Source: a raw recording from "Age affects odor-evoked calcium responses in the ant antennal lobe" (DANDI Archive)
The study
The authors image odour responses in the antennal lobe of living clonal raider ants (Ooceraea biroi) and ask whether odour coding differs between young, nurse-like workers (about two weeks old) and older, forager-like workers (about two months old). Ants received five general odorants or two alarm pheromones, at 3% or 48% in paraffin oil, or the solvent alone.

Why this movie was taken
It is one trial of that collection, not chosen for what it shows: a 61-day-old worker given 3% ethylpyrazine, a general odorant, triggered from 2.4 to 7.4 s. GCaMP6s (brighter when calcium rises) is in the Orco-positive olfactory sensory axons in the glomeruli. Two-photon, right antennal lobe; up is lateral, right is anterior. Top row: mean of 4 planes 25-70 µm deep; bottom row: mean of 4 planes 85-130 µm deep; glomeruli outside these planes are missed. Left: fluorescence, contrast set separately per row. Right: dF/F against the first 3 volumes (dark grey none, brighter a rise, black a fall). 40 volumes, 1.21 s apart, 0-47.18 s; 0.385 µm per pixel. Aligned in x and y only: depth shifts can cause flicker or lobe-wide mottling, and bleaching slow dimming.

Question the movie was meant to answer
Does calcium in the sensory axons change around the odour, and if so where, when and for how long?

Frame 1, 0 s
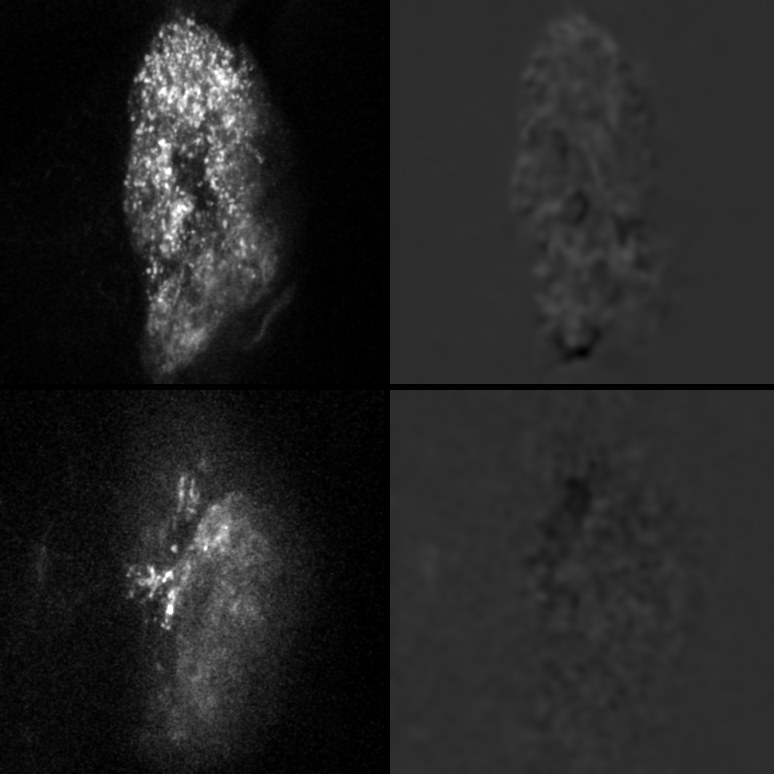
The olfactory sensory neurons of this ant are at rest, about 2.4 s before the odour is triggered. Their cell bodies sit in the antenna and send axons into the antennal lobe, where the terminals form glomeruli. In ants, as in other insects, neurons expressing the same tuning receptor, paired with the co-receptor Orco, generally converge on one glomerulus, so an odour's identity can be carried by which glomeruli become active. When spikes arrive, calcium enters the terminals, promotes transmitter release onto local and projection neurons, and brightens GCaMP6s. The test is whether weak ethylpyrazine recruits any of these inputs in an older worker.

Resting GCaMP6s already outlines the sensory arbours: densely speckled terminals fill the lateral and middle shallow lobe around a core poor in labelled axons, while the medial part is smoother. Deeper, bright strands that are probably axon bundles run along the posterior side of a dimmer, diffuse neuropil. The brightness reflects axon density, indicator level and depth as well as calcium, so it does not by itself mean activity.

Relative to baseline, which includes this volume, no glomerulus-shaped rise stands out. The faint mottling and small falls, at the shallow medial tip and beside the deep strands, are more likely slight depth shifts than inhibition.

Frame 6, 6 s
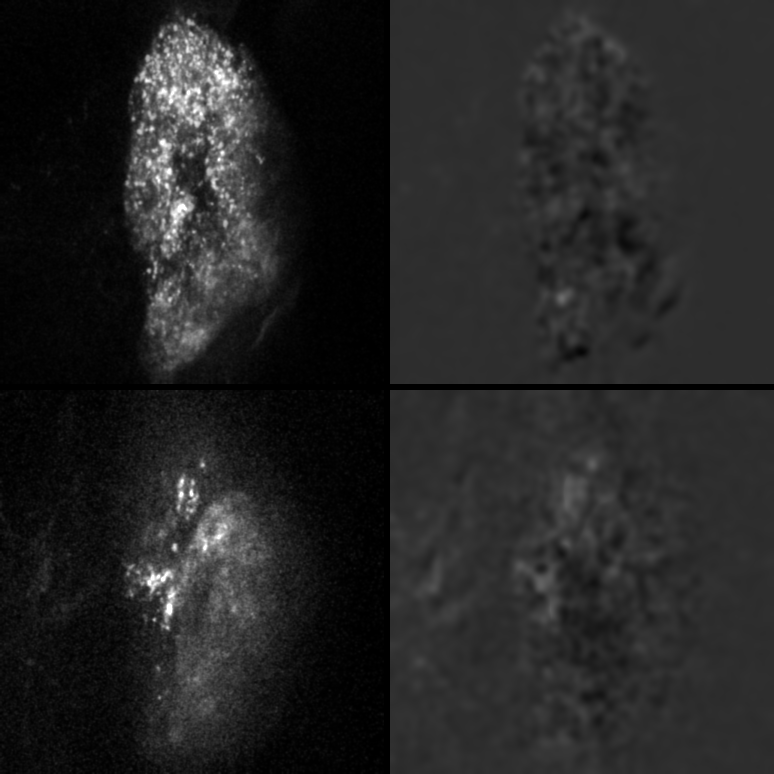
No sensory input responds convincingly to ethylpyrazine yet, although two small sites brighten while the odour is triggered. In the deep lobe, a compact oval around the paired lateral strands brightens within the volume starting at 2.4 s, by roughly a fifth over baseline, and weakens slightly by 6 s. This could be calcium entering one group of axons, but the onset is very close to the trigger, before much odour is likely to have reached the antenna, so movement is at least as likely. In a propionic acid trial of this same ant the lateral strands also brighten for a moment during the trigger, so the change is not special to ethylpyrazine. Because that first volume belongs to the baseline, the earlier dark patch here is largely the counterpart of this rise.

In the shallow medial lobe, a second, smaller focus appears by 4 s, about a quarter above baseline, and holds its place through 6 s, as sustained receptor drive would predict. The falls along the anterior and medial margins accompany displaced edges, including the fibre outside the lobe, so tissue movement explains them better than inhibition.

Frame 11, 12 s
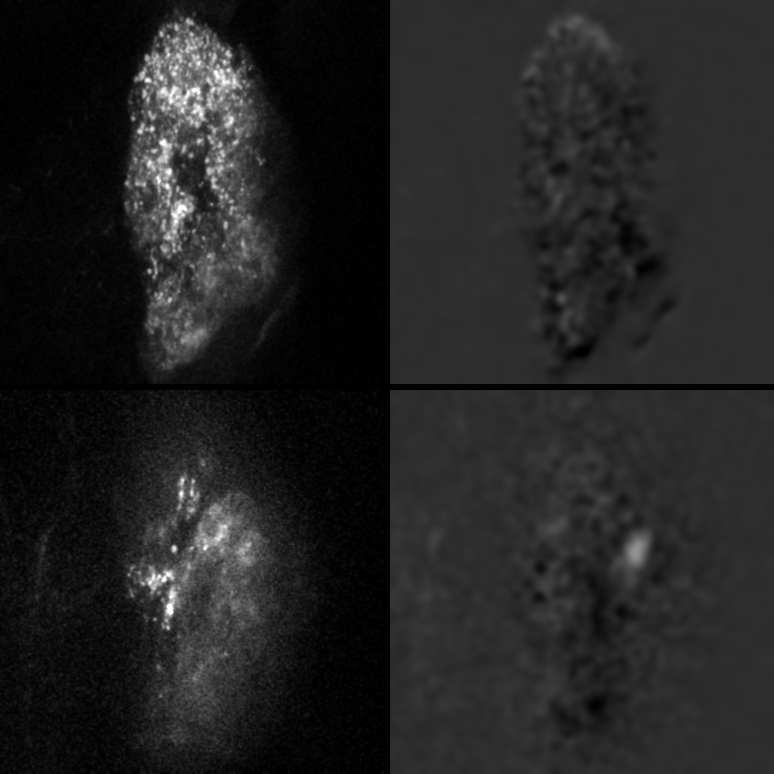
Sensory axons in a single deep glomerulus now show a convincing calcium rise, consistent with a narrow group of receptor neurons being recruited. A compact patch in the anterolateral neuropil, about 12 by 8 µm, is faint at 8 s, clear by 10 s and about 40% above baseline through 11-12 s, and its terminals now stand out in the fluorescence too. It grows in place while the neuropil around it stays at or below baseline, which movement would explain poorly.

The rise builds mostly after the trigger ends at 7.4 s. GCaMP6s usually reports calcium within a second, so indicator lag alone cannot account for this. Late arrival or lingering of dilute odour at the antenna is plausible. So is an offset response: in fly olfactory axons, many responses appear only after the odour stops (PMC5960692). Spontaneous activity is possible but less likely, because a second trial of this ant with the same odour shows the same site brightening at the same delay, and a propionic acid trial does not.

The two early candidates fade: the oval around the lateral strands weakens, returns at 11 s and is nearly gone by 12 s, and the shallow medial focus drops away after 6 s, so both were probably depth shifts. The shallow lobe otherwise shows no clear glomerular response.

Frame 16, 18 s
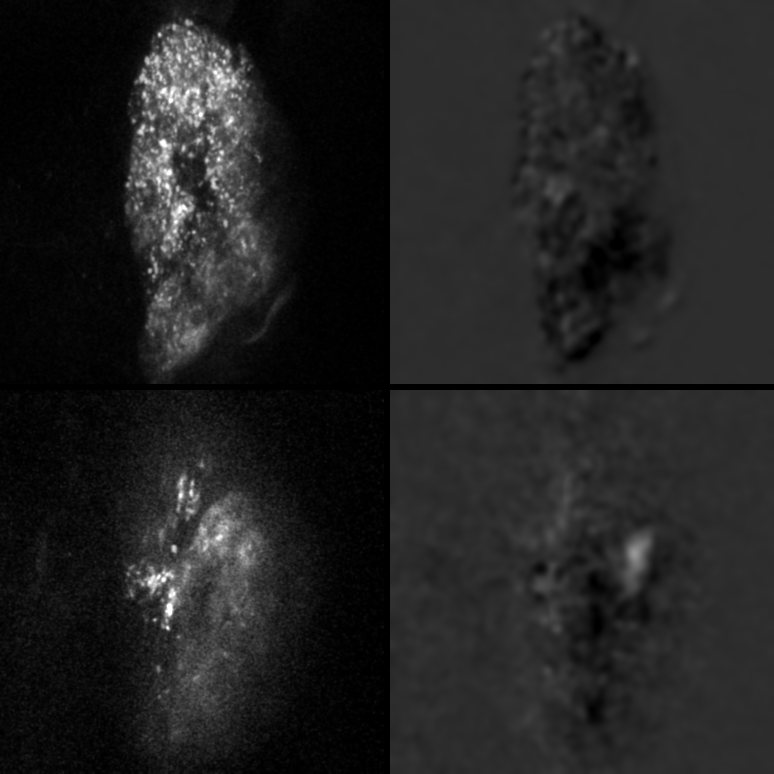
The sensory axons of the one deep anterolateral glomerulus keep their calcium high, about ten seconds after the trigger ended. The rise is strongest around 13 s and then eases, yet it is still clear at 18 s. GCaMP6s usually fades within a few seconds, so calcium is probably still entering these terminals, as it would if their receptor neurons kept firing. Lingering odour or slow receptor shut-off could drive this; ongoing activity unrelated to the odour is not excluded.

From 16 s the active patch stretches medially. More of the same arbour, or a neighbouring glomerulus, may have joined in, but a small depth shift could expose the same terminals differently.

The lobe did move: the paired lateral strands dim sharply at 15 s alone and recover by 16 s, supporting depth shift as the source of the early oval. The broader shallow anteromedial fall at 18 s coincides with the outside fibre changing, so it is poor evidence for inhibition. No shallow glomerulus shows a sustained rise.

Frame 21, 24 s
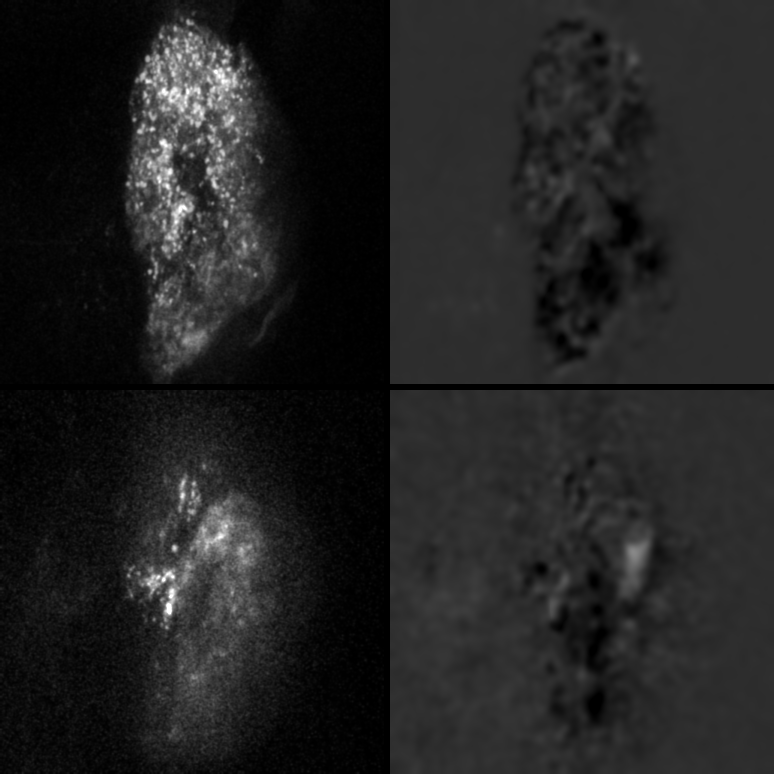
The receptor neurons feeding the deep anterolateral glomerulus are probably still active, since their terminals hold raised calcium about 17 s after the trigger ended. The rise stays near 40-45% above baseline, climbs briefly at 22 s almost to its 13 s peak, and is weaker, about 35%, at 23-24 s. GCaMP6s left over from one brief burst should have faded by now, so either spikes keep arriving or the terminals are clearing calcium unusually slowly. A level this steady means little adaptation reaches the terminals; in flies too, olfactory terminal calcium stays high while firing at the antenna adapts (PMC6581506), so sustained calcium need not mean undiminished firing. Lingering odour or spontaneous firing could also hold it up.

The paired lateral strands dim again at 19 s and largely recover by 21 s, while this glomerulus stays bright, so brief depth shifts do not account for its signal. Its medial extension also persists, which makes flicker a poorer explanation and more of the same arbour, or a close neighbour, likelier.

The shallow anteromedial fall persists but changes shape from volume to volume, fitting drift and bleaching better than inhibition. A faint spot on the shallow anterolateral margin brightens by about a fifth at 22-23 s; lying on the lobe's edge, it is more likely displacement than a second responding glomerulus.

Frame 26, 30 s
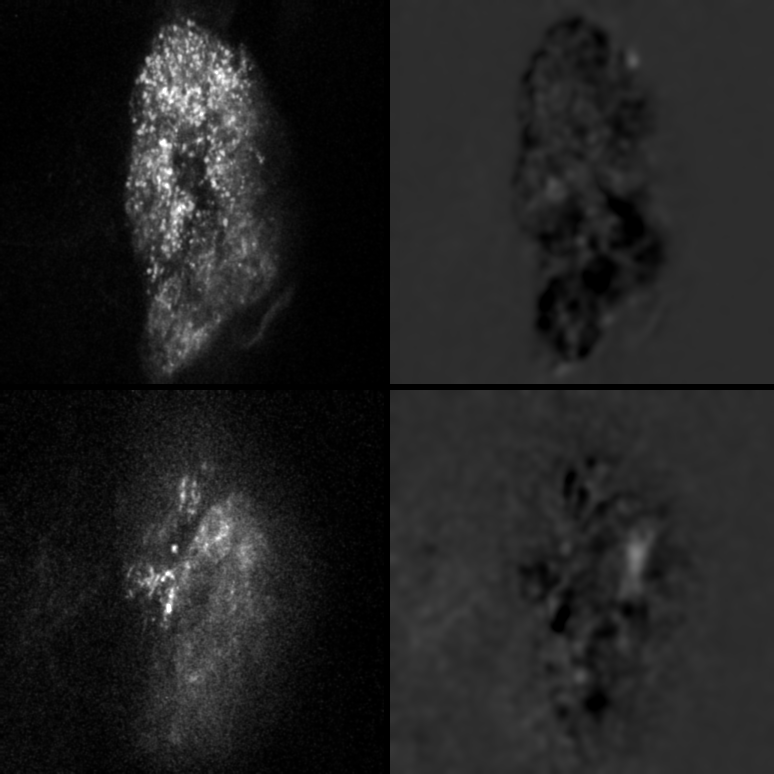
The sensory axons of the deep anterolateral glomerulus still hold raised calcium about 23 s after the trigger ended, though less than near their peak. The rise stays clear through 27-28 s, dips at 29 s and partly recovers by 30 s, when it is about 30% above baseline. The neuropil around it dips at 29 s too, so that wobble is probably movement on top of a slow decline. Such a slow fall fits receptor neurons that are still firing but easing off, as odour clears or receptors adapt. Slow calcium clearance, or spontaneous firing unrelated to ethylpyrazine, could look the same.

The medial extension shrinks at 27-29 s and returns at 30 s, so I was too confident that its persistence argued against flicker; a second glomerulus is not established.

The oval around the lateral strands brightens again at 27-28 s, almost as strongly as during the trigger and without a new odour pulse, and gives way to falls by 30 s. That repeat strengthens the depth-shift reading of the early oval. Shallow medial spots also flash at 28 s, but they lie some 8-17 µm medial to the early focus, which itself only returns to baseline, so they say little about what that focus was.

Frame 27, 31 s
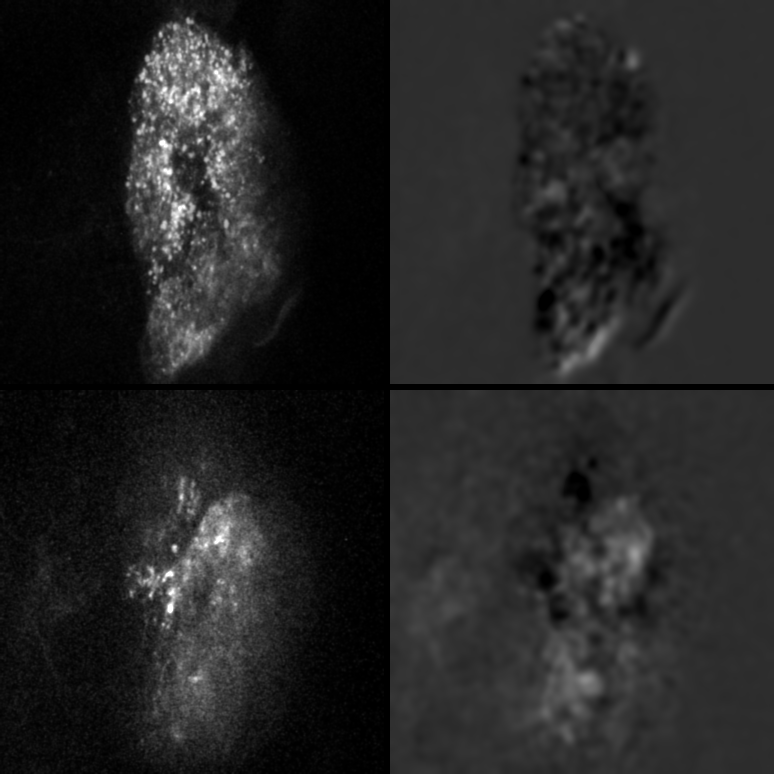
The antennal lobe moved between these two volumes, so the sudden, broad deep brightening cannot yet be read as many sensory axons being recruited at once. Within 1.2 s, raised signal spreads from the anterolateral glomerulus across the neighbouring lateral neuropil, and the medial deep lobe goes from slightly below its early level to nearly a fifth above it. At the same moment the fibre outside the lobe is displaced, the speckle pattern of the shallow medial lobe changes, its margin brightens along the edge, and even faint tissue posterior to the lobe brightens. A shift in depth, perhaps from muscle or gut movement in the live ant, could bring different axons and glomeruli into the imaged planes and produce these changes together. The paired lateral strands are a poorer witness: they were already dimming over the previous two volumes and fall only a little further now, about as low as in earlier brief dips that came without any broad rise.

A real burst of input to many glomeruli may therefore have coincided with the movement; it would not move the fibre, but nothing here rules it out.

The original glomerulus remains among the brightest spots, consistent with continuing calcium elevation about 24 s after the trigger ended, although its size and amplitude cannot be judged reliably in this volume.

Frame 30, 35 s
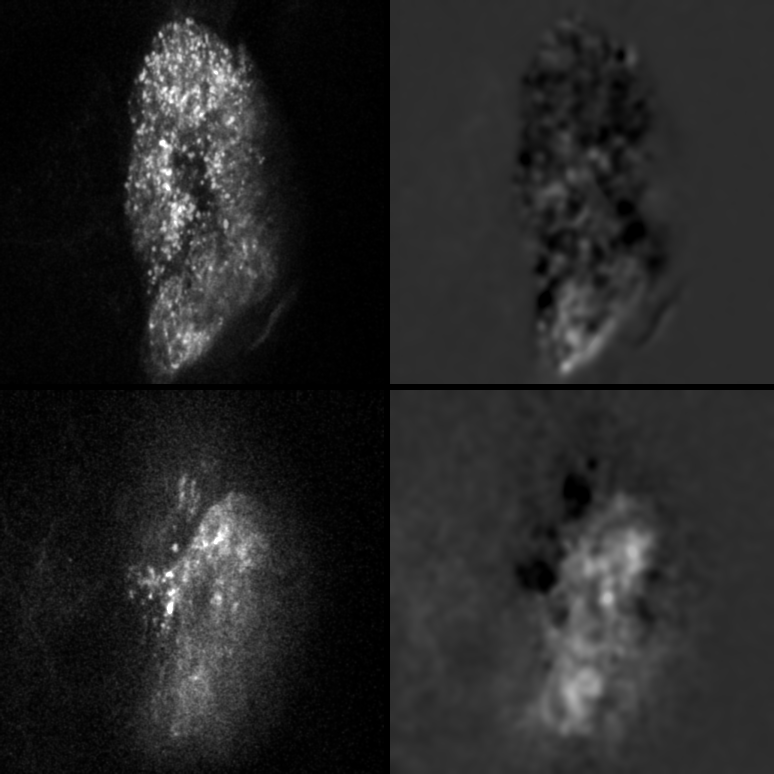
The antennal lobe has probably settled slightly out of place, but movement alone may not explain the widespread deep rise. The rise persists through 33-34 s, then strengthens at 35 s into a nearly continuous band from the anterolateral glomerulus to the medial lobe, whose signal roughly doubles its gain over baseline in one volume. The posterior axon strands stay patchily reduced and the lateral ones low, while the shallow medial neuropil, smoother at rest, shows more distinct speckled terminals. Exchange of labelled axons through the imaged planes could explain the dim strands and the new texture.

Yet the lateral strands are little darker than in the brief dips at 15 and 19 s, when the neuropil did not brighten. Calcium entering terminals across many glomeruli would brighten the neuropil and make faint terminals stand out. A late burst of sensory input on top of a small displacement is therefore a serious alternative; about 28 s after the trigger ended, it would not be tightly timed to the odour.

The anterolateral glomerulus remains among the brightest sites. Continuing calcium elevation in its terminals is plausible, but its surroundings rise with it, so its apparent strengthening is not evidence of renewed firing there.

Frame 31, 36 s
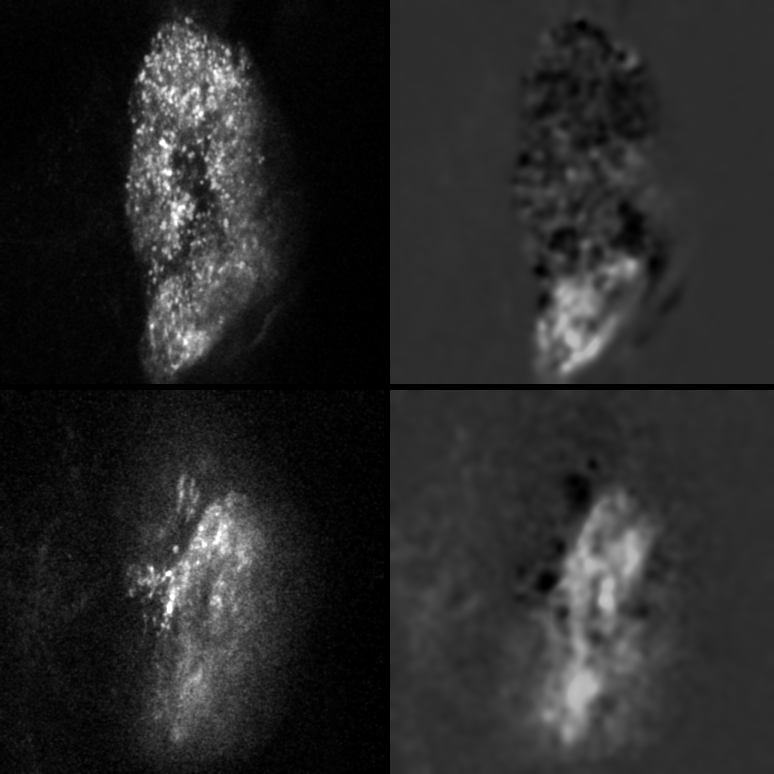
The medial antennal lobe brightens strongly within one volume, and calcium entry into many medial terminals is now as plausible as further movement. The shallow medial lobe goes from a patchy edge to most of its neuropil, from about 16% to nearly 50% above its early level, while the lateral lobe hardly changes. The deep medial lobe rises with it. The fibre outside the lobe fades and changes shape at the same time, so the tissue did shift, by roughly 1 µm within the plane. However, the tissue posterior to the lobe does not brighten further, and the posterior and lateral strands partly recover, as if the original axons were returning to the imaged planes just as the medial signal climbs.

A tilt that brings brighter axons into both sets of planes remains possible. If the rise is calcium, its abrupt, shared onset suggests a common drive to many receptor neurons or terminals. About 29 s after the trigger ended, that is hard to tie to the odour itself.

The anterolateral glomerulus remains raised but is now an elongated patch hardly distinct from its neighbours, so its own activity cannot be judged in this volume.

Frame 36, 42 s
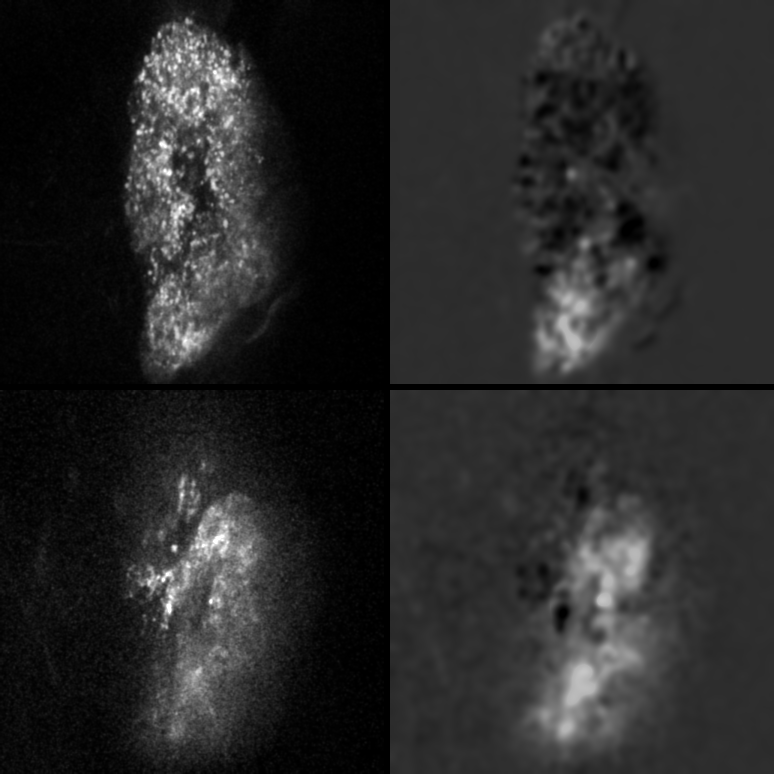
The antennal lobe drifts most of the way back, yet the medial rise stays, which favours real calcium entry into many medial sensory terminals. From 38 to 41 s the in-plane displacement of the shallow medial lobe nearly vanishes, the lateral strands recover almost to their early level and the posterior tissue fades to baseline. Over the same seconds the medial neuropil holds about 40-50% above its early level, shallow and deep. A rise caused only by displacement should have shrunk as the tissue returned. Its speckle pattern still differs from the earlier one, so part of the change may be a lasting depth offset.

The anterolateral glomerulus becomes recognisable again as a compact bright area, with a small spot just medial to it; both persist to 42 s with slight weakening. It stands well above its surroundings, so calcium is probably still raised in these terminals about 35 s after the trigger ended, though its exact level is uncertain.

The shallow lateral fall eases across many glomeruli together at 39-41 s and deepens again at 42 s; such shared, reversible swings suggest movement rather than inhibition of separate inputs.

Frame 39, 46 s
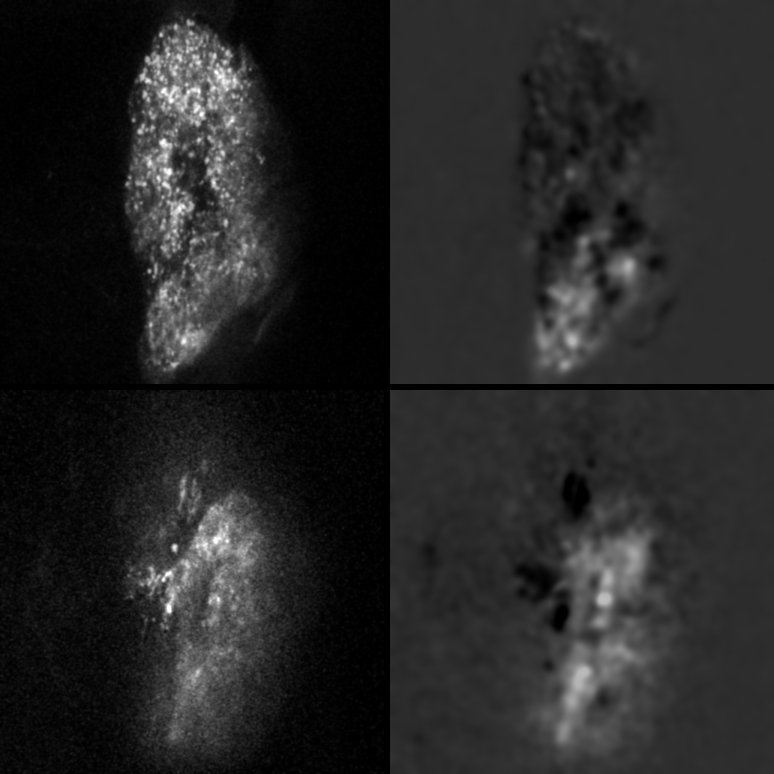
The anterolateral glomerulus may still hold raised calcium about 39 s after the trigger ended, but its signal is easing. Its patch stays in place through 46 s, dimmer than at 42 s, with the small spot just medial to it persisting. Weaker receptor firing or slow calcium clearance could explain this, but so could bleaching or changing depth, so no decay rate can be read from it.

The medial rises, shallow and deep, also shrink, each losing about a third between 42 and 46 s. Slowly clearing calcium would do this, and so would tissue moving back. The lobe is certainly still moving: the paired lateral strands fall sharply at 46 s alone, and the posterior strands darken with them. A shallow anteromedial spot, already bright when the medial lobe rose at 36 s, fades at 45 s and returns at 46 s as the outside fibre also shifts, so its flicker is probably movement rather than repeated activity.

The compact rise at 10-30 s therefore remains the best evidence that weak ethylpyrazine recruited sensory axons. Its return at the same site and delay in this ant's second trial makes chance spontaneous activity unlikely, although no solvent trial is available for comparison.

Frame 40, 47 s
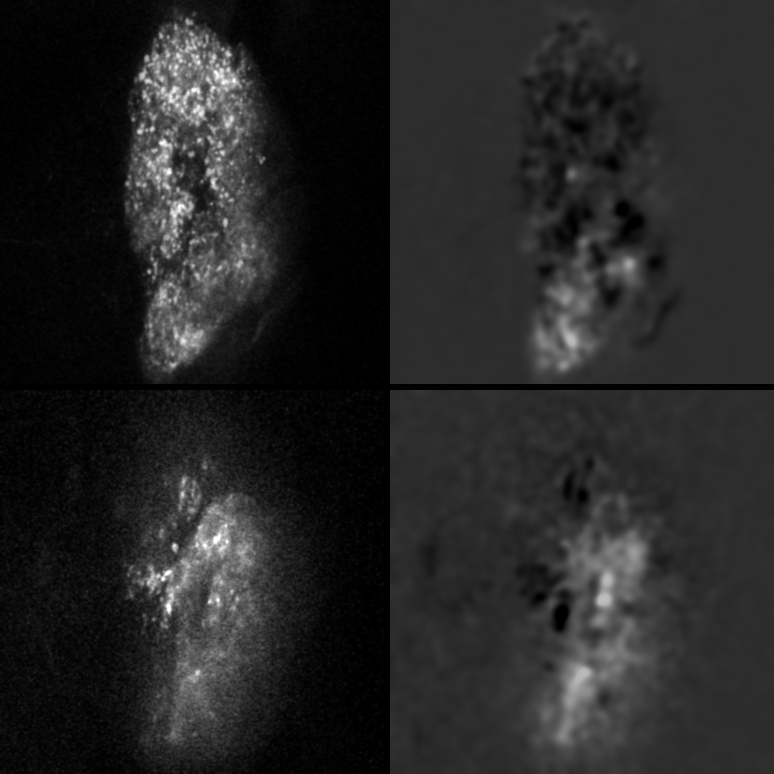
The recording ends with the anterolateral glomerulus still above its early calcium level, about 40 s after the trigger ended, and no new sensory input joins. Its patch and the small spot just medial to it change little from 46 s; the patch is nearly half above baseline, but about 20 points of that are shared with the surrounding neuropil. Residual firing or slow calcium clearance remains possible, and displaced tissue could hold up part of the signal.

The lobe is still shifting: the paired lateral strands partly return, so their deep fall at 46 s was brief, and a faint rim brightens along the lateral edge of the deep neuropil, as a moving boundary would. The outside fibre changes again while the shallow lateral fall becomes more mottled, which favours movement and bleaching over inhibition. The medial rises and the shallow anteromedial spot persist, weaker than around 40 s, and their mixture of calcium and displacement cannot be fully separated.

The trial supports one late, prolonged response in a single glomerulus, followed by a broader medial rise whose link to the odour is not shown. Recruitment is sparse only within the sampled planes.

